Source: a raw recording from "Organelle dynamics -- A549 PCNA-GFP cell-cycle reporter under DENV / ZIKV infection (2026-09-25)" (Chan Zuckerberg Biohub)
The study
A549 human lung adenocarcinoma cells, endogenously tagged with PCNA-GFP (a reporter of DNA replication foci in S phase), were left uninfected or infected with dengue or Zika virus at MOI 5 (70,000 cells seeded per well) and imaged live on the mantis correlative label-free and light-sheet microscope. The collection has 33 fields per condition with this marker.

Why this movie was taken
It is one dengue field (MOI 5) from that collection, not chosen for what it shows. Left panel: PCNA-GFP fluorescence in white. Right panel: label-free phase of the same field, one plane. 0.227 µm per pixel; 91 frames, 30 min apart, from 3 h to 48 h after infection, so virus was added before the first frame. No channel reports which cells are infected. The fluorescence is a projection that may not span the cells' whole depth, reduced in size and shown with gamma 0.55 and fixed contrast; the brightest parts can saturate. Bleaching, drift and focus are not corrected. Fields of one well can overlap, so they are not independent replicates. Uninfected (C2) and Zika (C4) movies share the layout.

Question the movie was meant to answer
How do PCNA-GFP signal, cell-cycle behaviour and cell shape change, if at all, over two days in a dengue-exposed culture, compared with uninfected and Zika-exposed cells?

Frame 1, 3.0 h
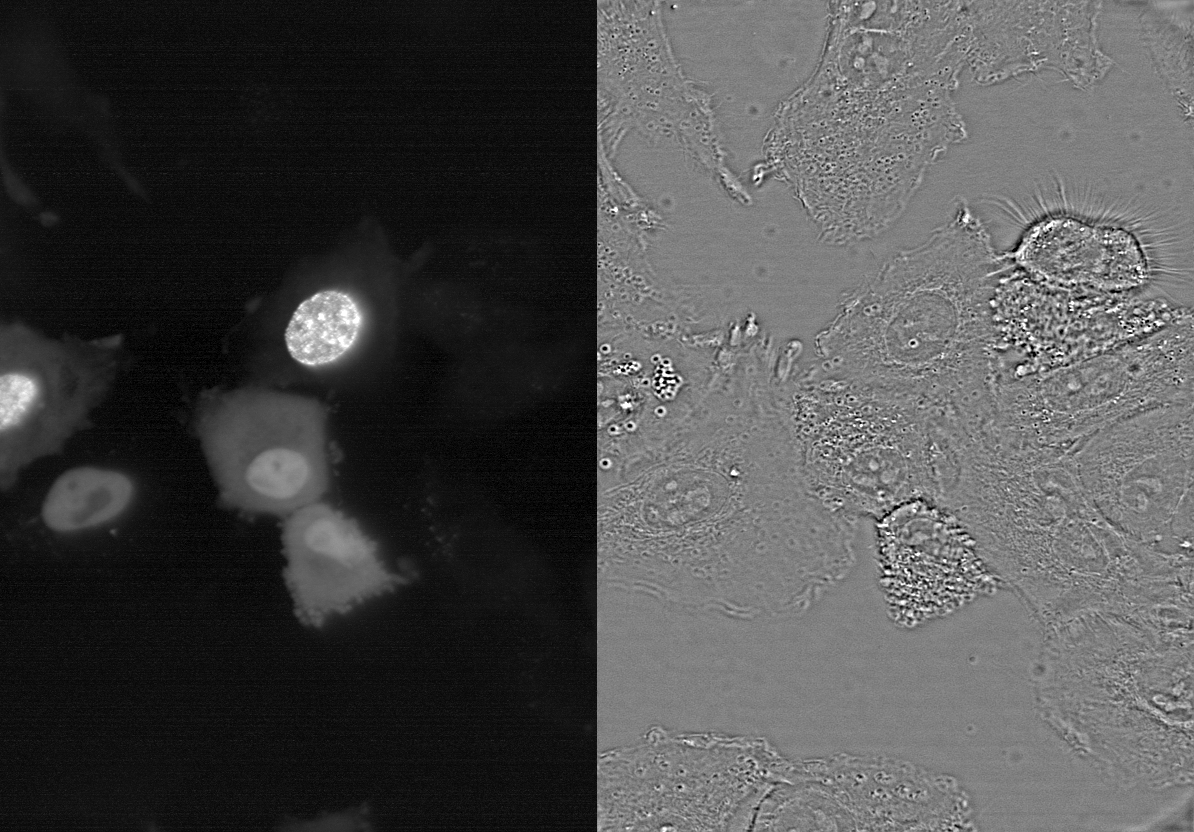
These A549 lung epithelial cells carry PCNA-GFP, a readout of DNA replication. PCNA is the ring-shaped clamp that holds polymerases on DNA; it is diffuse in the nucleus in G1 and G2 and gathers into foci at replication sites in S phase. Dengue is an RNA virus that replicates on remodelled ER membranes in the cytoplasm, so any effect on host DNA replication would be indirect, through stress, cell-cycle signalling or death. At 3 h, known infection kinetics put it around entry and early translation, and nothing here shows which cells are infected.

The culture is asynchronous and sparse. Two cells are replicating DNA: their nuclei are bright and filled with PCNA foci, and the larger clusters in the fully visible one suggest mid to late S. A neighbour has diffuse nuclear PCNA excluded from its nucleoli, so it is in G1 or G2. Two touching cells also hold much PCNA-GFP in the cytoplasm; the lower, compact and granular, shows little nuclear enrichment, possibly from stress or its thickness. Many spread cells in phase have little or no detectable GFP, so the reporter covers only a subset. One such cell is rounded on radiating retraction fibres, from division or from detachment; this frame cannot say which.

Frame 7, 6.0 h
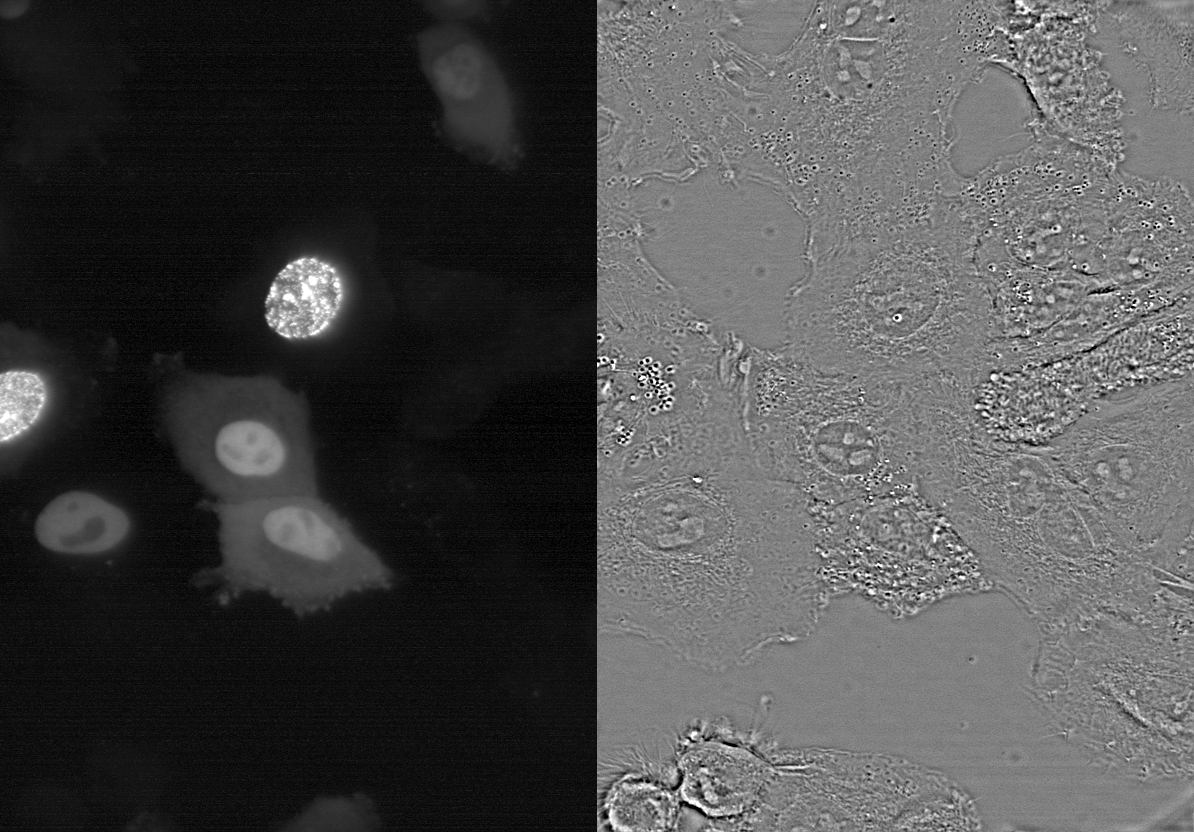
The culture keeps cycling, with no visible sign of arrest or widespread death. In the fully visible S-phase cell, PCNA redistributes within the nucleus: the foci become coarser and sharper against a darker nucleoplasm, and the faint cytoplasmic signal fades. That fits replication moving on through mid to late S; it is still replicating at 6 h. Its diffuse neighbour shows no S-phase foci.

The two touching cells flatten, and their PCNA becomes more clearly nuclear, with nucleoli more sharply excluded. They are probably recent daughters re-importing PCNA in G1, a better explanation than stress, though thinning also improves nuclear contrast and their division was not seen.

A PCNA-GFP cell at the field's edge retracts at 5.0 h, blebs at 5.5 h with PCNA filling it, and by 6.0 h spreads with PCNA back in a nucleus: a newborn leaving mitosis. A weakly labelled cell rounds by 3.5 h, splits into two blebbing cells by 4 h and respreads by 4.5 h: another mitosis. The cell rounded at 3 h is already replaced by flat cytoplasm by 3.5 h, arguing against detachment. Two newly rounded, touching cells at the lower edge may be a further division. Infection status remains unknown.

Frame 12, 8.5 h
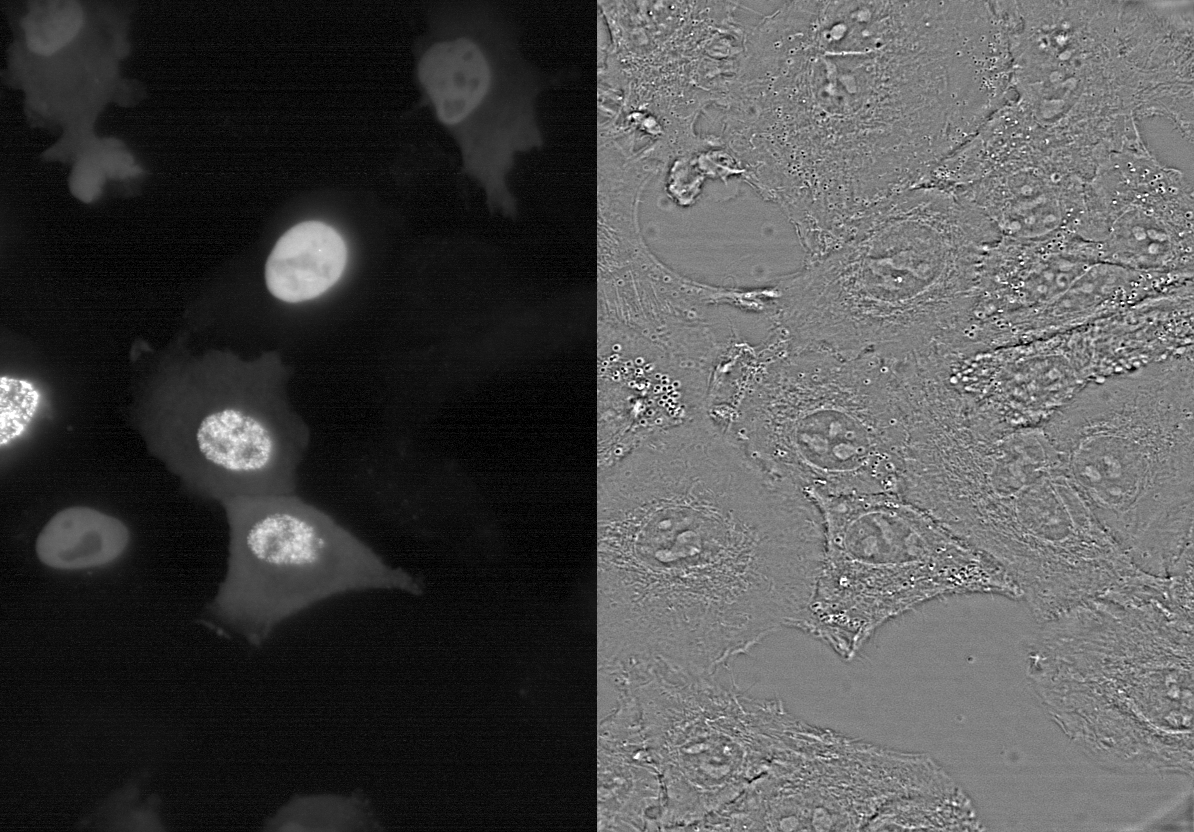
The cells are still crossing replication checkpoints on both sides of S phase. The fully visible S-phase cell finishes replication: its PCNA condenses into fewer, large foci by 7.5 h, typical of late-replicating heterochromatin, then disperses through a bright nucleus by 8.0 h with only a few specks left. PCNA has been unloaded from DNA rather than degraded, so the cell is probably in G2.

The two touching cells start replicating together: both nuclei are diffuse at 6.5 h and full of fine foci at 7.0 h. They have therefore passed from G1 into S, and this synchrony strengthens the case that they are sisters. The cell at the field's edge remains in S, and the diffuse neighbour is unchanged.

The rounded pair has respread by 6.5 h, supporting division. At the field's corner, a PCNA-GFP cell rounds at 7.5 h with PCNA filling it evenly, blebs at 8.0 h and has PCNA concentrating in a nucleus again by 8.5 h: another mitosis, partly out of view. Nothing here points to a dengue-induced block.

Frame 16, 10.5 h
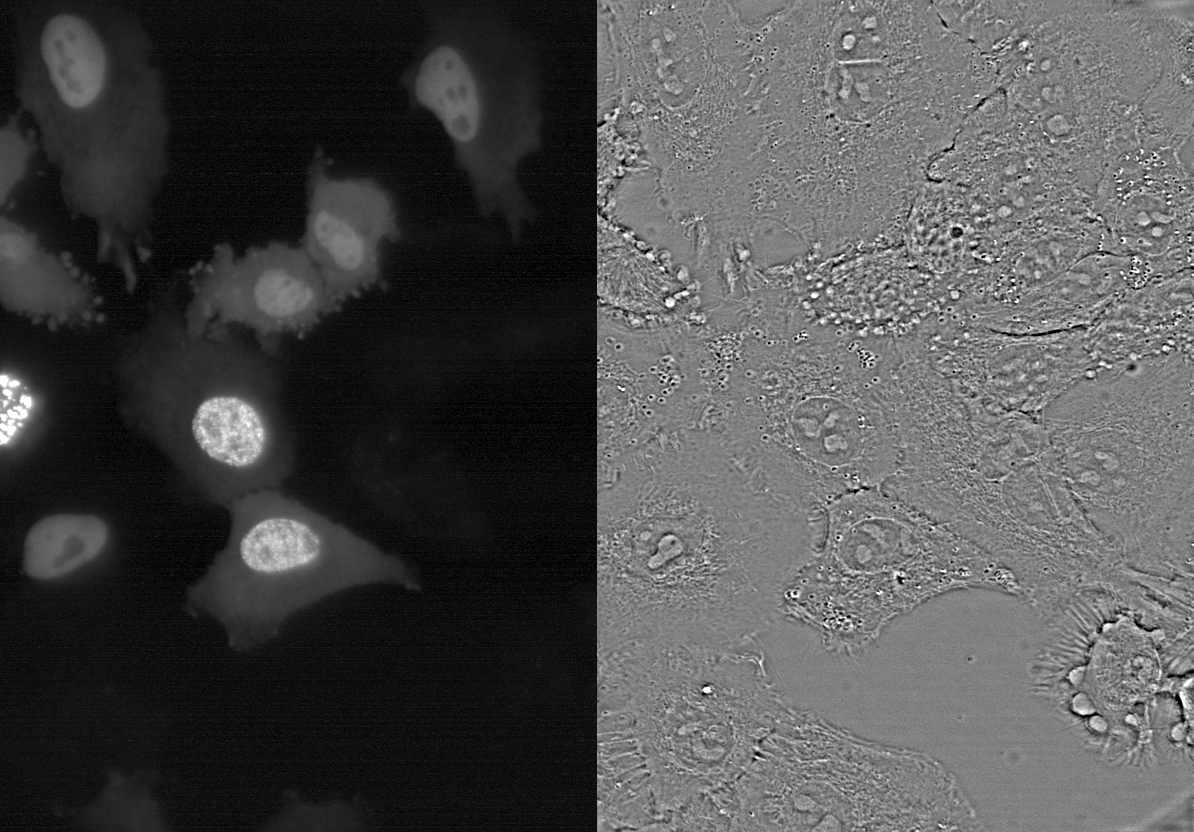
The cell I placed in G2 divides, confirming that call: it passed from late S through mitosis in the presence of virus, though its own infection status is unknown. PCNA is confined to the nucleus at 9.0 h, but by 9.5 h the cell has rounded and PCNA fills it evenly, so the nuclear envelope has broken down. Two round daughters follow at 10.0 h, and by 10.5 h they are spreading and blebbing, with PCNA returning to re-formed nuclei. The dimming therefore largely reflects dilution into the cytoplasm. G2 lasted only about 1 to 1.5 h. The newborns resemble the touching pair at 3 h, supporting their reading as sisters, with a short G1.

A cell at the adjacent edge rounds at 10.0 h and is replaced by two, probably another division. A weakly labelled cell, still spread at 10.0 h but with its nucleoli no longer distinct, retracts abruptly by 10.5 h and blebs on retraction fibres, from mitosis or death.

The edge S-phase cell's foci coarsen, indicating late S; the sisters keep replicating, and the diffuse neighbour stays outside S.

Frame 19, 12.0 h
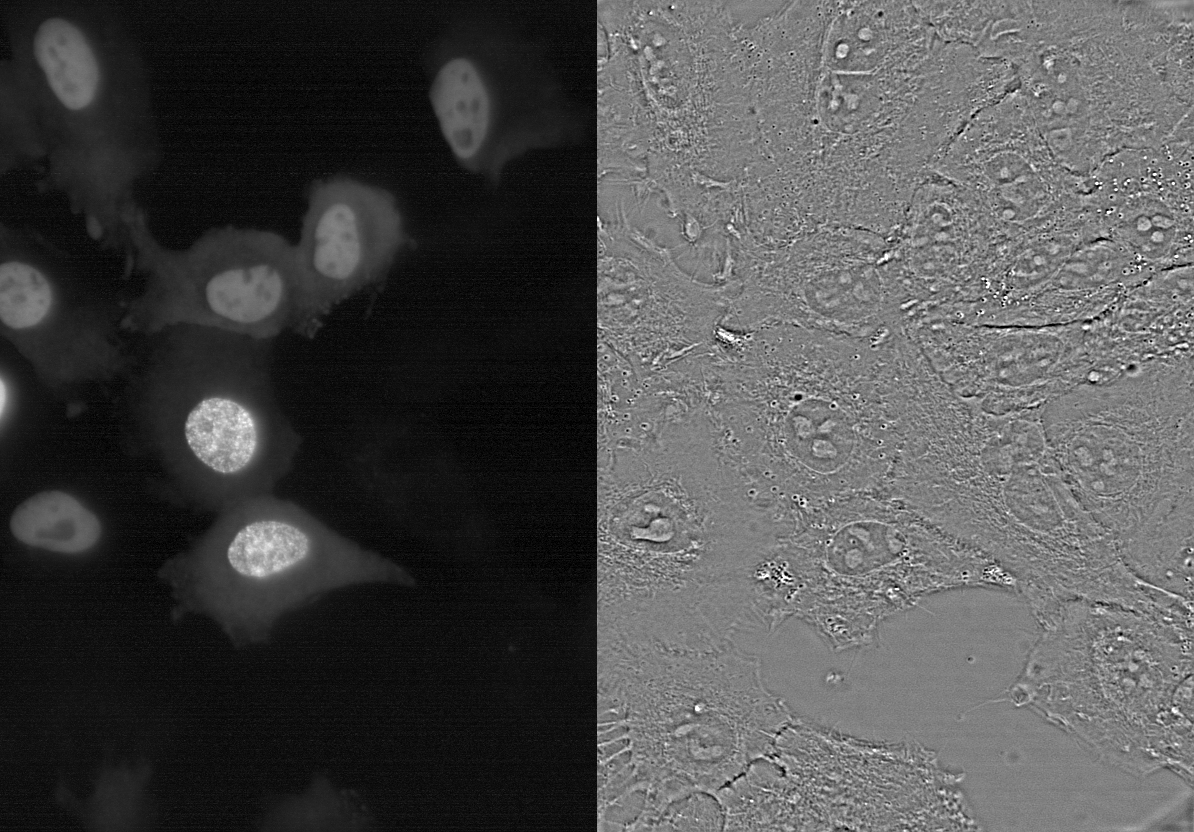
The newborn cells are rebuilding interphase, while the edge S-phase cell completes replication. In that edge nucleus, the large late-S clusters of 10.5 h are replaced by bright, nearly even PCNA with a few specks at 11.0 h. PCNA has probably been unloaded, placing the cell in G2.

In the two daughters, PCNA concentrates in growing nuclei and dark nucleoli sharpen as blebbing subsides and the cells flatten, consistent with continued nuclear import and resumed nucleolar assembly. A newborn from the adjacent edge division follows the same course.

The weakly labelled blebbing cell respreads by 11.0 h and stays attached, favouring mitotic exit over death. Another at the lower edge rounds on retraction fibres at 11.5 h and is flattening by 12.0 h, probably a division partly out of view.

The sisters are still in S five hours on, their nuclei full of foci. The diffuse neighbour has shown neither S nor division for nine hours, so a long G1 or quiescence is likelier than ordinary G2; G2 arrest remains possible. Cycling shows no general block.

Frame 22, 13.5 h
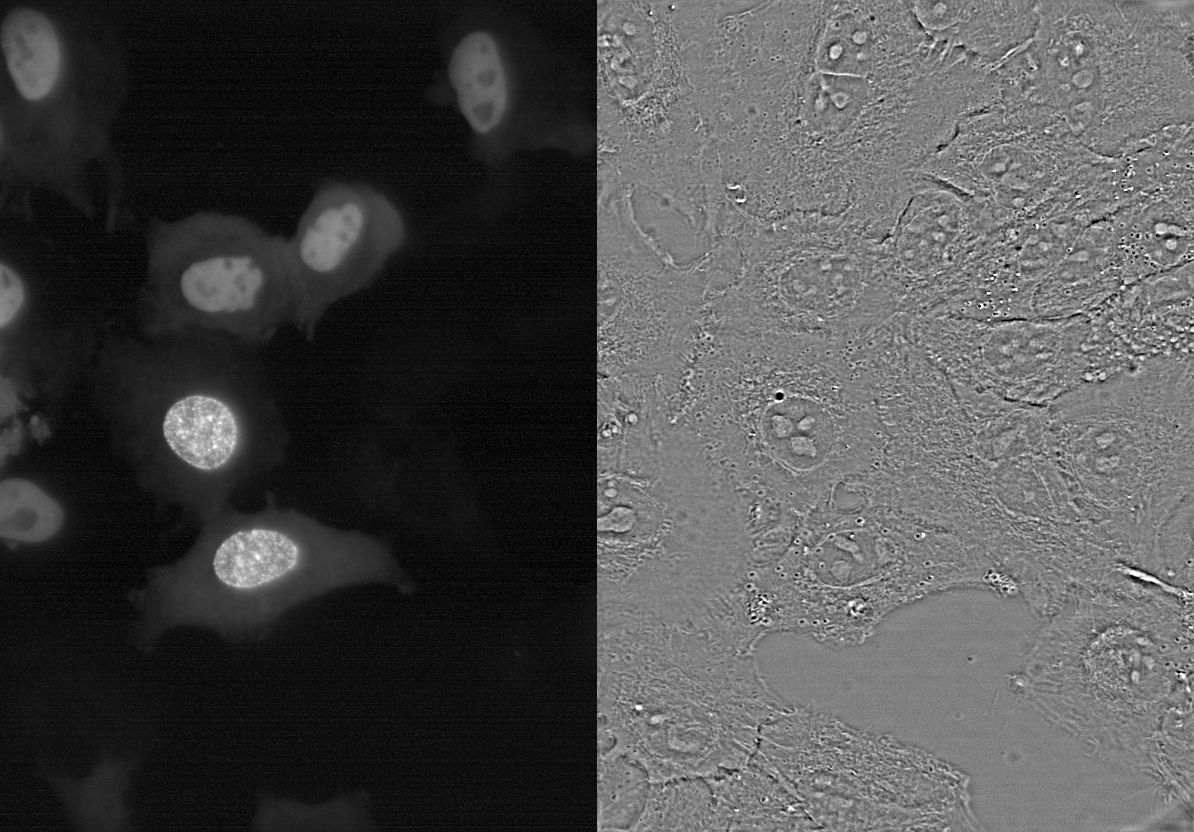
The sister cells are moving from early towards mid S phase, about 6.5 h after their foci first appeared. Their fine, crowded PCNA foci become sharper and coarser, and by 13.5 h they also trace parts of the nuclear rim. This fits replication forks shifting from early-firing euchromatin towards heterochromatin at the nuclear periphery. Both nuclei change together, so their timing is still shared.

The edge cell I placed in G2 probably enters mitosis. Its intense nuclear PCNA gives way at 12.5 h to a broader, dimmer, even signal, as expected when the nuclear envelope breaks down, and lobed, bleb-like cytoplasm follows by 13.0 to 13.5 h. Most of the cell is out of view, so its daughters cannot be confirmed. G2 would again be roughly 1.5 h.

The two newborn cells spread further with diffuse, nucleolus-excluded PCNA and no foci, consistent with G1. The long-diffuse neighbour is unchanged. Replication and division still show no general block.

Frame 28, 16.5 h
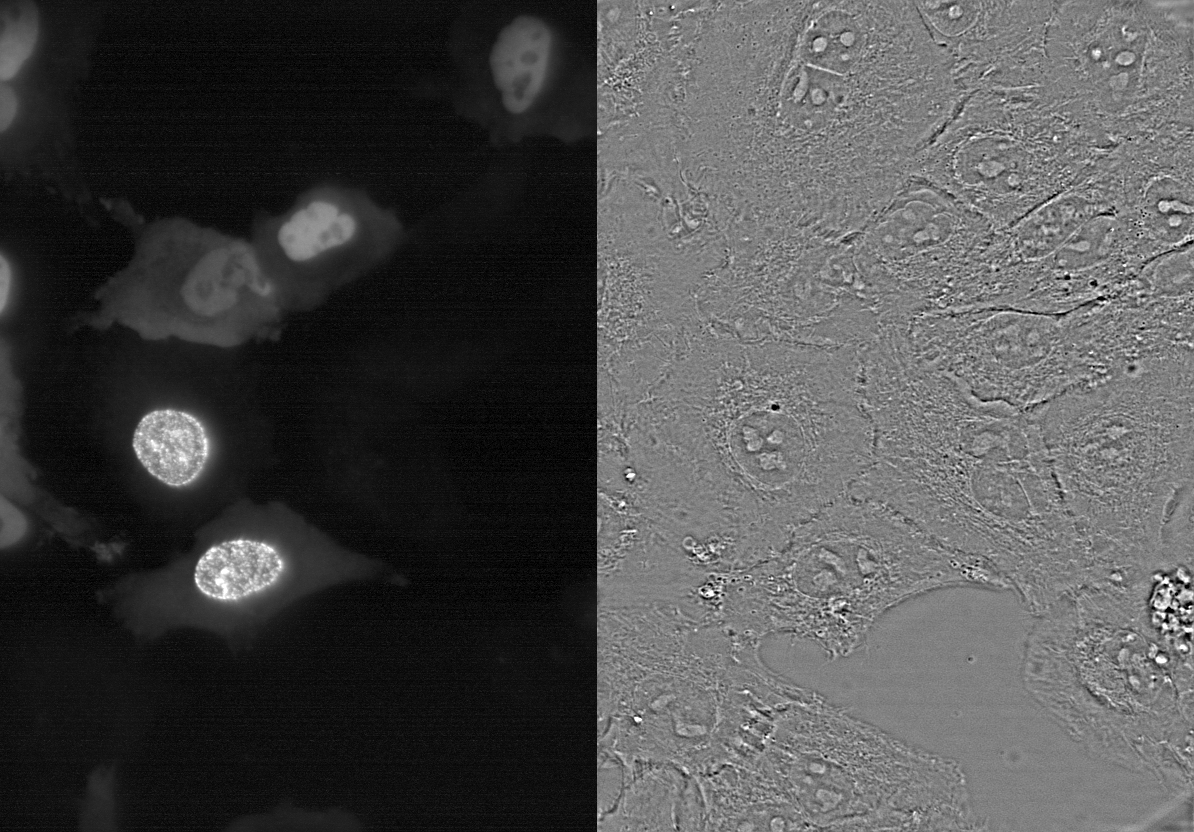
One newborn daughter loses nuclear containment, probably through rupture of its nuclear envelope about 4 to 5 h after division. A small PCNA-filled bleb herniates from the nucleus at 14.5 h. By 15.0 h the nucleus has dimmed and the cytoplasm brightened, as expected if PCNA leaks out. The cell stays flat with a recognisable nucleus, so this is not mitosis. PCNA remains largely cytoplasmic to 16.5 h around a distorted, lobed nucleus, suggesting slow or failed repair. Its sister stays intact, which points to a local defect. Weak lamina or mechanical strain could cause this without infection, so dengue cannot be blamed.

The S-phase sisters keep advancing: PCNA outlines the nuclear periphery and gathers into larger clusters, fitting mid to late S. The lower sister now looks slightly ahead, so their synchrony is loosening.

A refractile, vesiculated mass, probably a dying cell or its remains, appears at the field's edge by 15.5 h; its origin was not seen.

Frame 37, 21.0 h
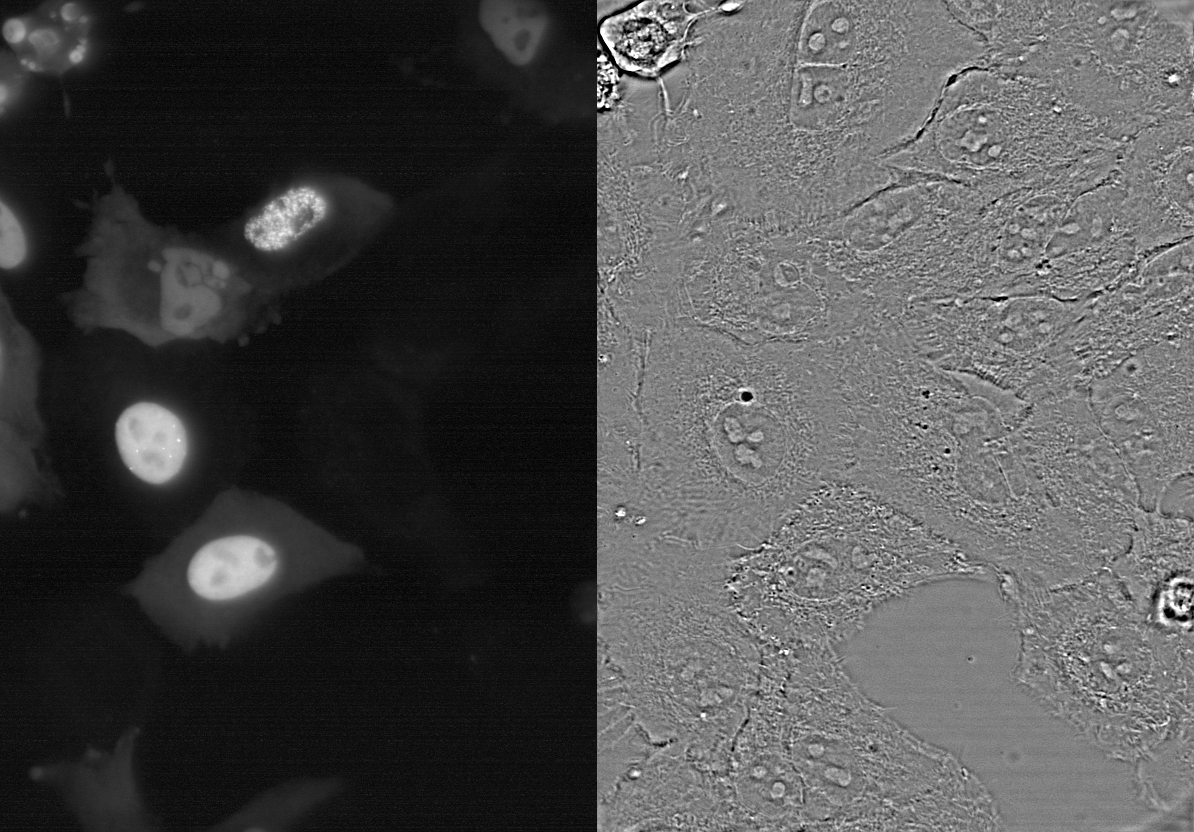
The two S-phase sisters both finish replication, but about 3 h apart. The lower goes from coarse clusters at 17.0 h to nearly even nuclear PCNA by 18.0 h, and the upper from large late-S clusters at 20.0 h to diffuse with a few specks by 21.0 h. S phase lasted about 11 and 14 h. The lower sister has not divided after 3 h, already longer than the earlier short G2.

The intact newborn enters S abruptly between 19.0 and 19.5 h, about 9 h after birth. Its ruptured sister partly re-concentrates PCNA in a blebbed nucleus by 19.0 h, then loses contrast from 20.0 h, suggesting partial resealing and another leak rather than simply failed repair. It shows no foci, so damage may be delaying S.

At the field's corner, two neighbouring PCNA-GFP cells die together. Their nuclei are smooth at 19.0 h; by 19.5 h both cells have contracted into dense blebbing masses, and in the more visible one PCNA is packed into a condensed nucleus that breaks into round bodies by 20.0 h. That sequence is apoptosis. Both died outside S phase. The timing permits a viral cause but cannot establish one. A weakly labelled cell meanwhile rounds at 17.0 h and is flat again by 17.5 h, probably after division.

